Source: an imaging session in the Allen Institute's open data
# A restless eye changes which cells see a familiar picture

A running mouse watches the same photograph flash again and again. One neuron in its visual cortex answers the flashes while another stays nearly silent. Then the eye jumps sideways, and the two cells trade places. The photograph has not changed.

This session is full of such events. The mouse had no task to do, ran in bursts, and usually set off from rest with a flick of the eye. For excitatory cells at middle depth in primary visual cortex, the position of the eye typically predicted the response to a picture better than running, pupil size or elapsed time did. A small set of cells signalled the eye movements themselves, even on a blank screen. Another set stayed subdued while the pictures kept coming and became active when they paused.

## The circuit and the experiment

Primary visual cortex (V1) receives the retina's signals through the thalamus. Each of its neurons responds to contrast in a limited patch of the retinal image, its receptive field. Excitatory cells pass the result on to other layers and areas. Local inhibitory cells, and inputs related to movement and arousal, set how strongly they respond.

The Allen Institute imaged about 240 excitatory cells in one plane, 375 micrometres deep, in a 111-day-old male mouse. That depth is probably near the border of layers 4 and 5. The cells made GCaMP6s, a protein that brightens with the calcium that enters during firing. "Activity" below means firing inferred from this slow signal, after removing the glow of the surrounding axons and dendrites, the neuropil.

The mouse had been trained to lick for water when a repeating picture changed, and had seen these eight pictures in 16 earlier sessions. This was its first passive session with them, with the water spout withdrawn. For an hour, pictures appeared for a quarter of a second, separated by half a second of grey. The picture changed 352 times, and 187 flashes were skipped. Five minutes of grey screen came before and after, and ten showings of a 30-second film ended the session.

The basic picture code was sparse. Eighty-six cells (36%), here called picture cells, were clearly driven during the flash, and 57 of them gave more than half their best response to just one picture. Each picture drove 10 to 25 of them. Counting weaker responses brings the responsive share to about half. The population identified the picture on 97% of single flashes.

## 1. Most runs from rest begin with an eye movement

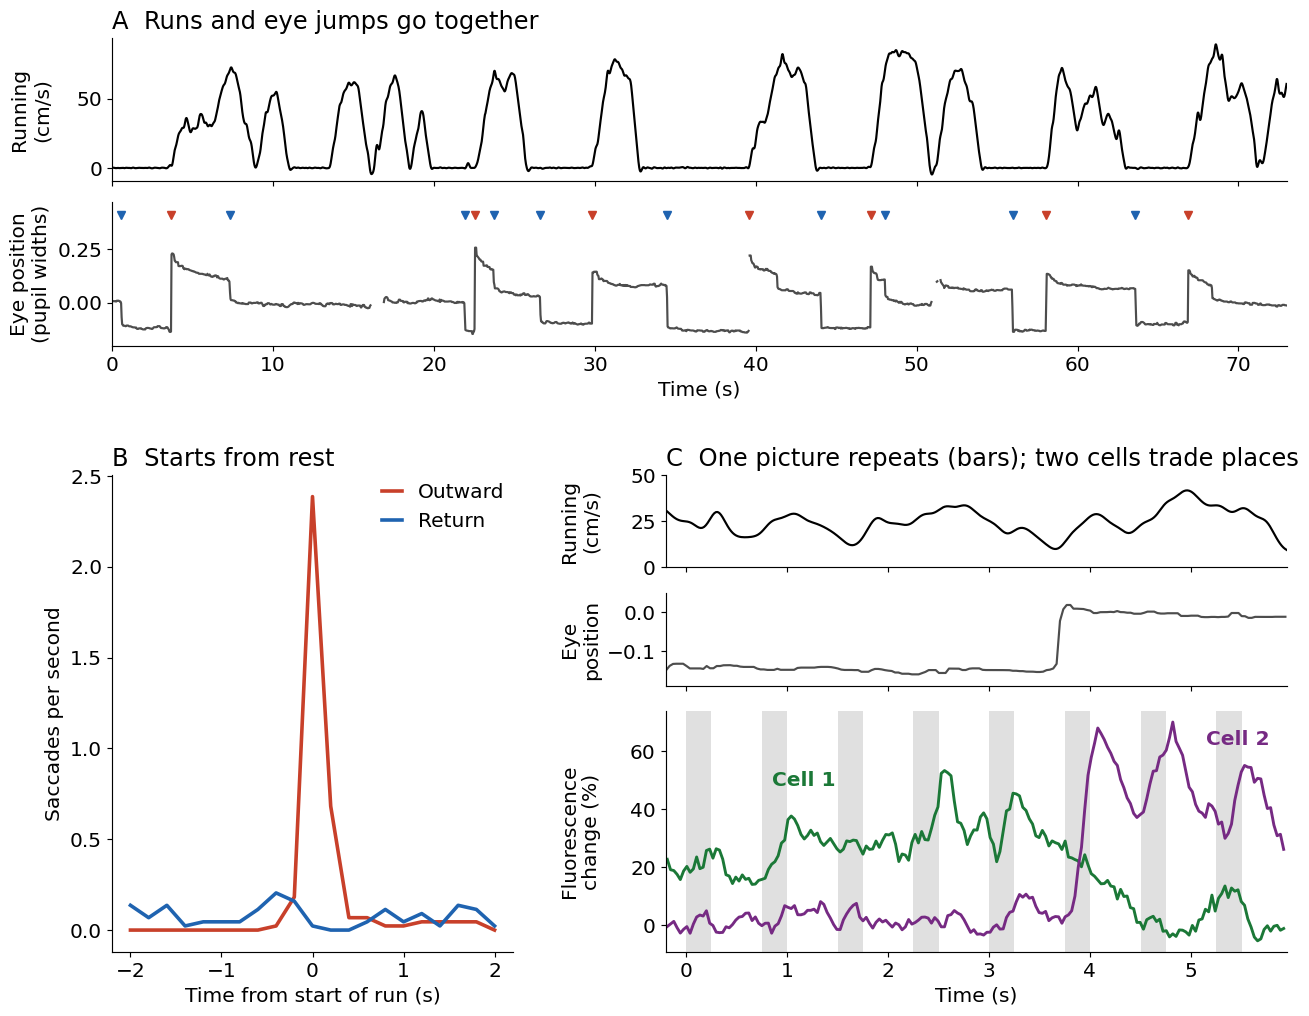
The head-fixed mouse ran on its disc for two-thirds of the picture hour and covered about 900 metres. It also made at least 599 saccades, or rapid eye jumps, during the session, about eight a minute while the pictures played. They were almost purely horizontal and typically moved the pupil by a fifth to a quarter of its own width.

Of 221 starts after a rest of a couple of seconds or more, 70% came within half a second of a saccade in one particular direction, against 8% expected by chance (panels A and B). Only 6% came with a saccade the other way. I call the two directions outward and return, without implying which is towards the nose. Changes of picture, once the cue for reward, produced no reliable change in average speed, pupil size or saccade rate.

In other work, saccades in head-fixed mice accompany attempts to turn the head (Meyer, O'Keefe and Poort, 2020). My guess is that this mouse launched its runs with a habitual turn to one side. Whatever the cause, its cortex usually received a shifted image just as running began.

## 2. Eye position switches picture cells on and off

Panel C above shows an especially clear case of the exchange described at the start, with the mouse running throughout. The effect was widespread. In 64 of the 86 picture cells, the response to the best picture depended on eye position after allowing for running, pupil size and time. Forty-seven favoured the outward position and 17 the return position. In 62 cells the response differed more than twofold between the outer thirds of the eye's range, which lay about one saccade apart.

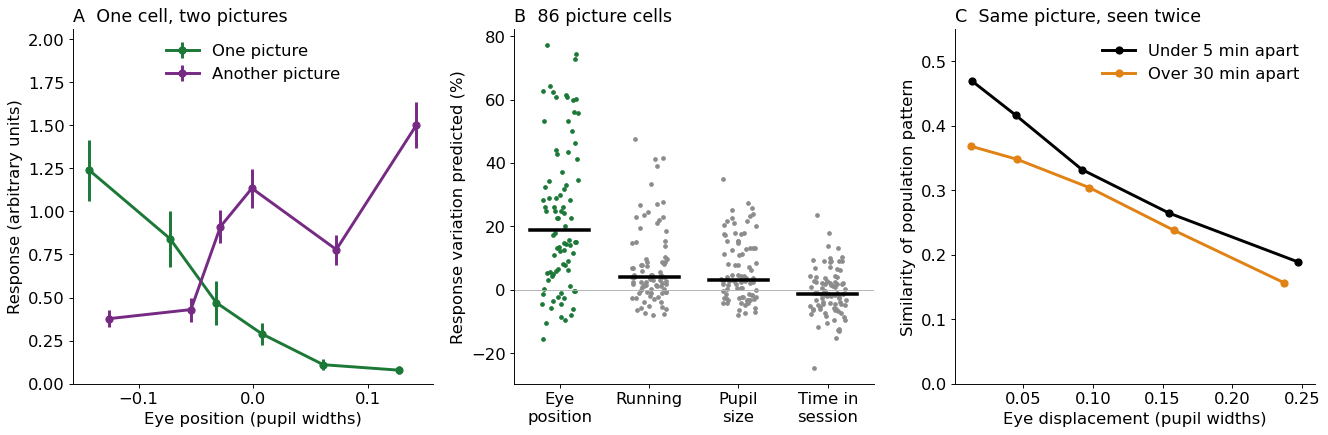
In the median cell, eye position predicted 19% of the flash-to-flash variation in response, and in 16 cells it predicted more than half (panel B). Running predicted 4%, pupil size 3%, and time in the session nothing. Other ways of measuring the response put the eye's share as low as 10%, but kept it first. Part of what looks like unreliability in these neurons therefore follows the eye.

Running cannot account for this. When a saccade fell between two flashes of the same picture, with the mouse running during both, the response stepped in the expected direction in 59 of the 64 cells. Sideways movement of the brain predicted almost nothing. The surrounding neuropil showed the opposite ranking, following running (13%) more than eye position (6%), so the cells did not inherit the effect from it.

The likely mechanism is simple: a saccade slides an edge or a patch of light into or out of the receptive field. The alternative is an eye-position signal that turns a cell's sensitivity up or down, but that should affect all pictures alike. Among 20 cells whose responses to at least two pictures depended on eye position, nine favoured opposite positions for different pictures (panel A). That is about what an arbitrary shift across unrelated photographs would produce. Receptive fields were not mapped, so this remains an inference.

## 3. One saccade alters the code more than half an hour does

A cell's favourite picture was only partly a fixed property. Between two interleaved samples of the hour, 70 of the 86 picture cells kept the same favourite. Between the first and last thirds of the hour, 54 did. Between the two ends of the eye's range, only 38 did.

The population behaved in the same way (panel C). With the mouse running and the eye in the same place, two flashes of a picture less than five minutes apart evoked patterns that correlated at 0.47. More than half an hour apart, the figure was 0.37. With the eye displaced by about one saccade, it fell to 0.19 even within five minutes. Some slow change therefore remains when gaze is matched, but it is about a third the size of the change caused by moving the eye.

The picture's identity survived the shift fairly well. Patterns from one end of the eye's range identified the picture at the other end on about 80% of flashes, where chance is 12.5%. For a given picture, the same population also revealed where the eye was pointing, with correlations of 0.66 to 0.92. Downstream areas thus receive a code that mixes what is shown with where it falls on the retina. Presumably they gain tolerance by pooling cells whose receptive fields differ.

## 4. Running doubles the response, at almost any speed

Running had its own effect. With eye position matched, the summed response of picture cells was 2.1 times larger during running than at rest, only a little below the unmatched figure of 2.3. Forty-eight cells were significantly enhanced and none was suppressed. Pictures could be identified on 99% of flashes during running and 92% at rest.

The effect resembled a switch. Relative to their overall average, responses stood at 0.52 at rest and 0.96 at speeds below 10 centimetres a second, although such speeds were mostly the beginnings and ends of sprints. They then stayed between 1.06 and 1.12 up to the fastest running. The pupil was about 5% wider during running, but very few cells followed pupil size once running, gaze and time were allowed for. This mouse's pupil varied over a narrow range, so the session says little about drowsiness.

Running and gaze therefore do different jobs: running raises the response of the whole group, while gaze helps select its members. Enhancement by running is well known in mouse V1. It is often attributed to reduced inhibition, although inhibitory cells themselves become more active when a running mouse views stimuli (Pakan and colleagues, 2016). The early plateau here suggests an input that reports the state of moving more than the speed.

## 5. Some cells report saccade direction on a blank screen

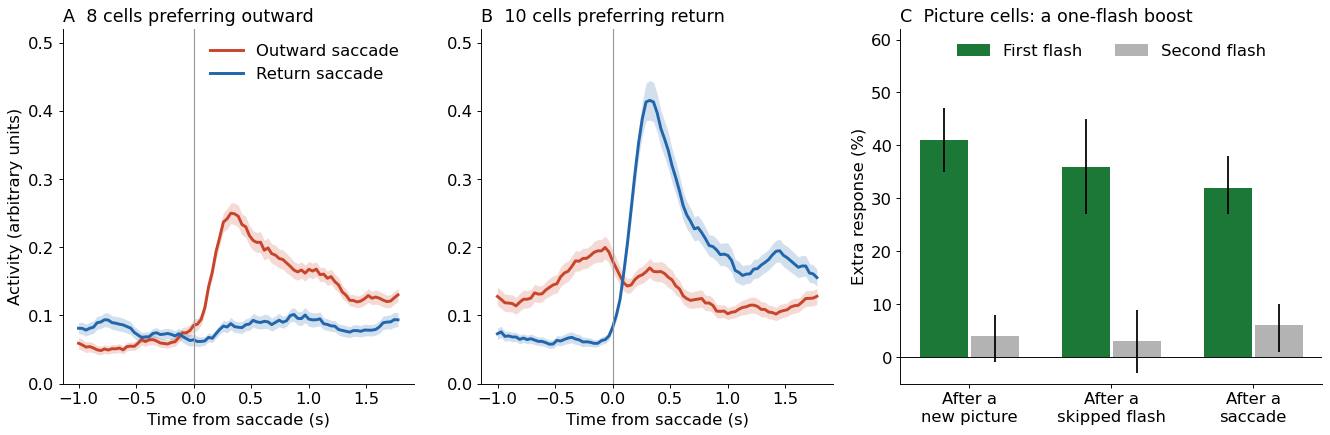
For this patch of cortex, a saccade was a bigger event than a new picture. Over the following 0.6 seconds, a return saccade raised total activity by about 50%. A change of picture raised it by 16% relative to an ordinary repeat. During the picture hour, 67 cells responded strongly after saccades, and 56 of them distinguished the two directions.

About half of those 56 were picture cells, apparently being carried onto their preferred feature, and their saccade responses typically shrank to about a fifth on the grey screen. But 18 cells clearly distinguished the two directions during the long grey periods, when no picture was present. Eight preferred outward saccades and ten preferred return saccades. Most were not picture cells.

Panels A and B show these same cells during the picture hour, a separate set of saccades. Their activity rose four- to sixfold after the preferred direction and peaked at about 0.3 seconds. Fourteen of the 18 individually confirmed their preference. Conversely, population patterns from the picture hour gave the correct direction for 70 of the 74 saccades made on grey.

Both groups also responded, more weakly, to run starts without a detected saccade, so they probably carry a signal about setting off as well. That may be why the return cells stir just before outward saccades (panel B). Running does not explain the direction signal, however. The return cells responded about equally whether the mouse was standing or running steadily, and the population gave the correct direction for 20 of the 21 grey-screen saccades made in mid-run. The brain moved sideways by only about a micrometre.

Miura and Scanziani (2022) showed that mouse V1 receives a non-visual signal of saccade direction from the pulvinar, a higher-order part of the thalamus, and that its effect grows with cortical depth. It is a plausible source here. Their neurons began responding just before the eye moved, a lead that the slow calcium signal could easily miss. However, a grey monitor has edges that move across the retina. This session shows that the response needs no picture, but cannot show that it needs no vision.

## 6. A saccade briefly refreshes the response to an old picture

Responses to a repeated picture weakened once and then held steady. The first flash of a new picture gave picture cells 41% more response than later flashes at the same eye position and running state. The flash after a skipped one gave 36% more. Such effects are usually explained by adaptation, for example synapses that weaken with use and recover with rest, which has been proposed as the memory that mice use in this task (Hu and colleagues, 2021).

A saccade did nearly as much (panel C). The first flash after it gave 32% more response, although the picture had not changed. In all three cases the excess had fallen to 3–6% by the second flash. The saccade boost was about 60% after return saccades and still about 20% during steady running, so it does not depend on the start of a run. It stayed near 30% or above however firing was inferred, whereas the boost for a new picture almost vanished by one method.

One explanation is that a shifted image lands on rested synapses. That predicts the largest boost in cells newly brought onto their preferred feature, but the proportional boost was about as large in cells moved away from it. The boost also faded during the grey gap, from about 50% when the saccade came in the last quarter-second before the flash to about 30% when it came a quarter-second earlier. A passing surge of excitability after saccades is therefore at least as likely. Either way, a downstream circuit that detected new pictures simply from extra V1 activity could be fooled by the mouse's own eye movements. The direction-selective cells could in principle warn it, though that is a guess.

## 7. Two groups of cells fill the gaps and pauses

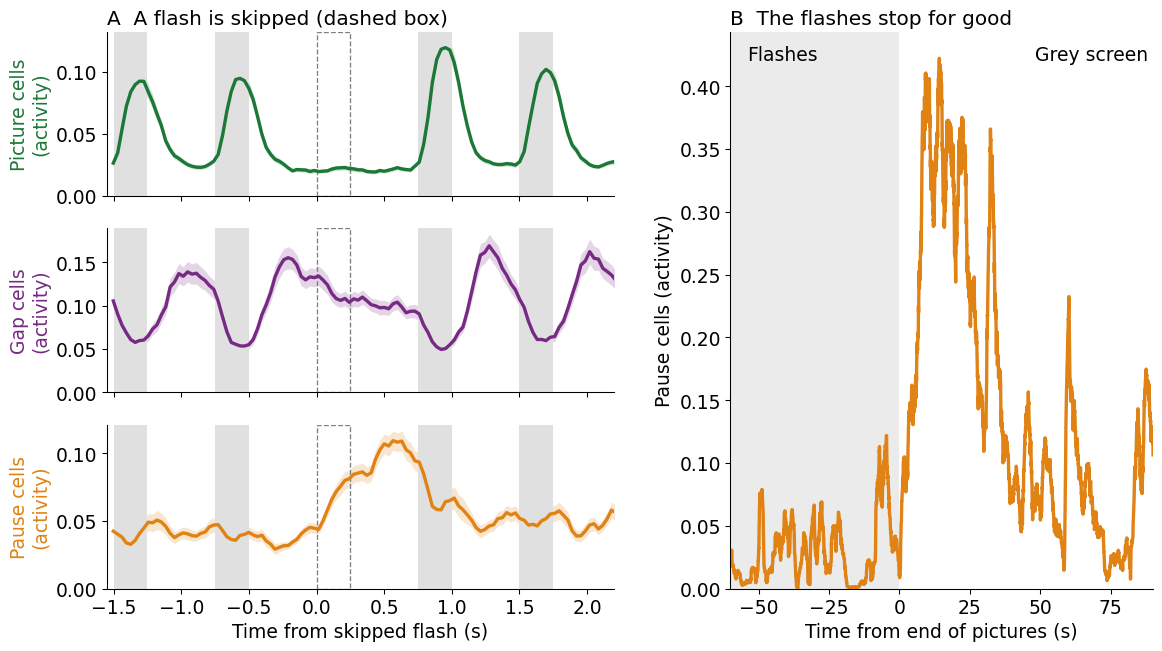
Twenty-two cells (9%) were most active in the grey gap between flashes. These gap cells peaked about 0.28 seconds after the picture disappeared and were pushed down by the next flash. Twenty-one of them depended on which picture had just been shown. When a flash was skipped, they missed their usual dip and slowly declined (panel A). Their behaviour fits a response to the removal of contrast, combined with inhibition during the flash. They included six of the 18 saccade-direction cells, though partly because both groups were among the more active cells.

A largely separate group of 24 cells (10%) needed a longer pause. These pause cells did little in ordinary gaps, but their activity climbed about threefold during a skipped flash and dropped when the pictures resumed. The rise was visible in their raw fluorescence while the neuropil was dimming. It was the same during running and rest, and occurred without saccades. In 14 of the cells the level reached depended on which picture had been repeating.

It is tempting to call this a signal of violated expectation, and the rise does begin at about the time the flash was due. But the same cells were about as active, on average, through the five minutes of grey that followed the pictures, when no flash was due. When the flashes stopped for good, they climbed for about ten seconds (panel B). Between 5 and 30 seconds, with the mouse almost still, the group was about seven times as active as in the preceding five minutes. Five cells supplied about three-quarters of that rise, and the typical cell only doubled. It happened once, but it exceeded any equally long stretch of the picture hour.

The simplest reading is that each flash suppresses these cells for longer than a normal gap lasts, and a pause releases them. Electrical recordings in the same task likewise found that visual cortical firing ramps through a skipped flash, without a distinct response to it (Nitzan and Buzsáki, 2025). Release alone does not explain why the pause cells were fairly quiet on the grey screen before the pictures began. However, the other cells were also only about half as active then as in the second grey period, so much of that difference was shared by the whole population.

## 8. Many quiet cells were waiting for a different stimulus

Nearly half the population, 113 cells, responded too weakly to join the picture, gap or pause groups. Yet 62 of these followed the film reliably from showing to showing, as did 146 cells in all (61%). Their quietness during the flashes therefore reflects, at least in part, how little of their preferred input eight still pictures supply.

The first showing of the film, coming after five minutes of grey, evoked 2.3 times the activity of the other nine. The mouse ran least during that showing and its pupil was barely wider, so this single event hints at adaptation within the visual pathway more than at arousal. Later showings still evoked about 1.5 times the activity of the picture hour.

The quieter cells also changed slowly. From the first quarter of the hour to the last, cells outside the picture and gap groups became roughly 40 to 80% more active, depending on the measure, while picture cells gained about 10%. This may be a real change in excitability. However, resting fluorescence rose by 16% over the session, the cells that brightened most gained most, and the imaged field slid by about 18 micrometres. A slow change of focus could contribute here, and also to the difference between the two grey periods and the slow change in the picture code.

## What this session adds

These results come from one plane in one mouse with a pronounced motor habit, and the proposed mechanisms were not tested by intervention. Within those limits, they show a familiar picture being represented by a shifting set of cells. Gaze helps select the cells, running doubles their output, and saccades add a brief boost along with a signal of their direction. Between pictures, about a fifth of the population takes its turn in the gaps and pauses.

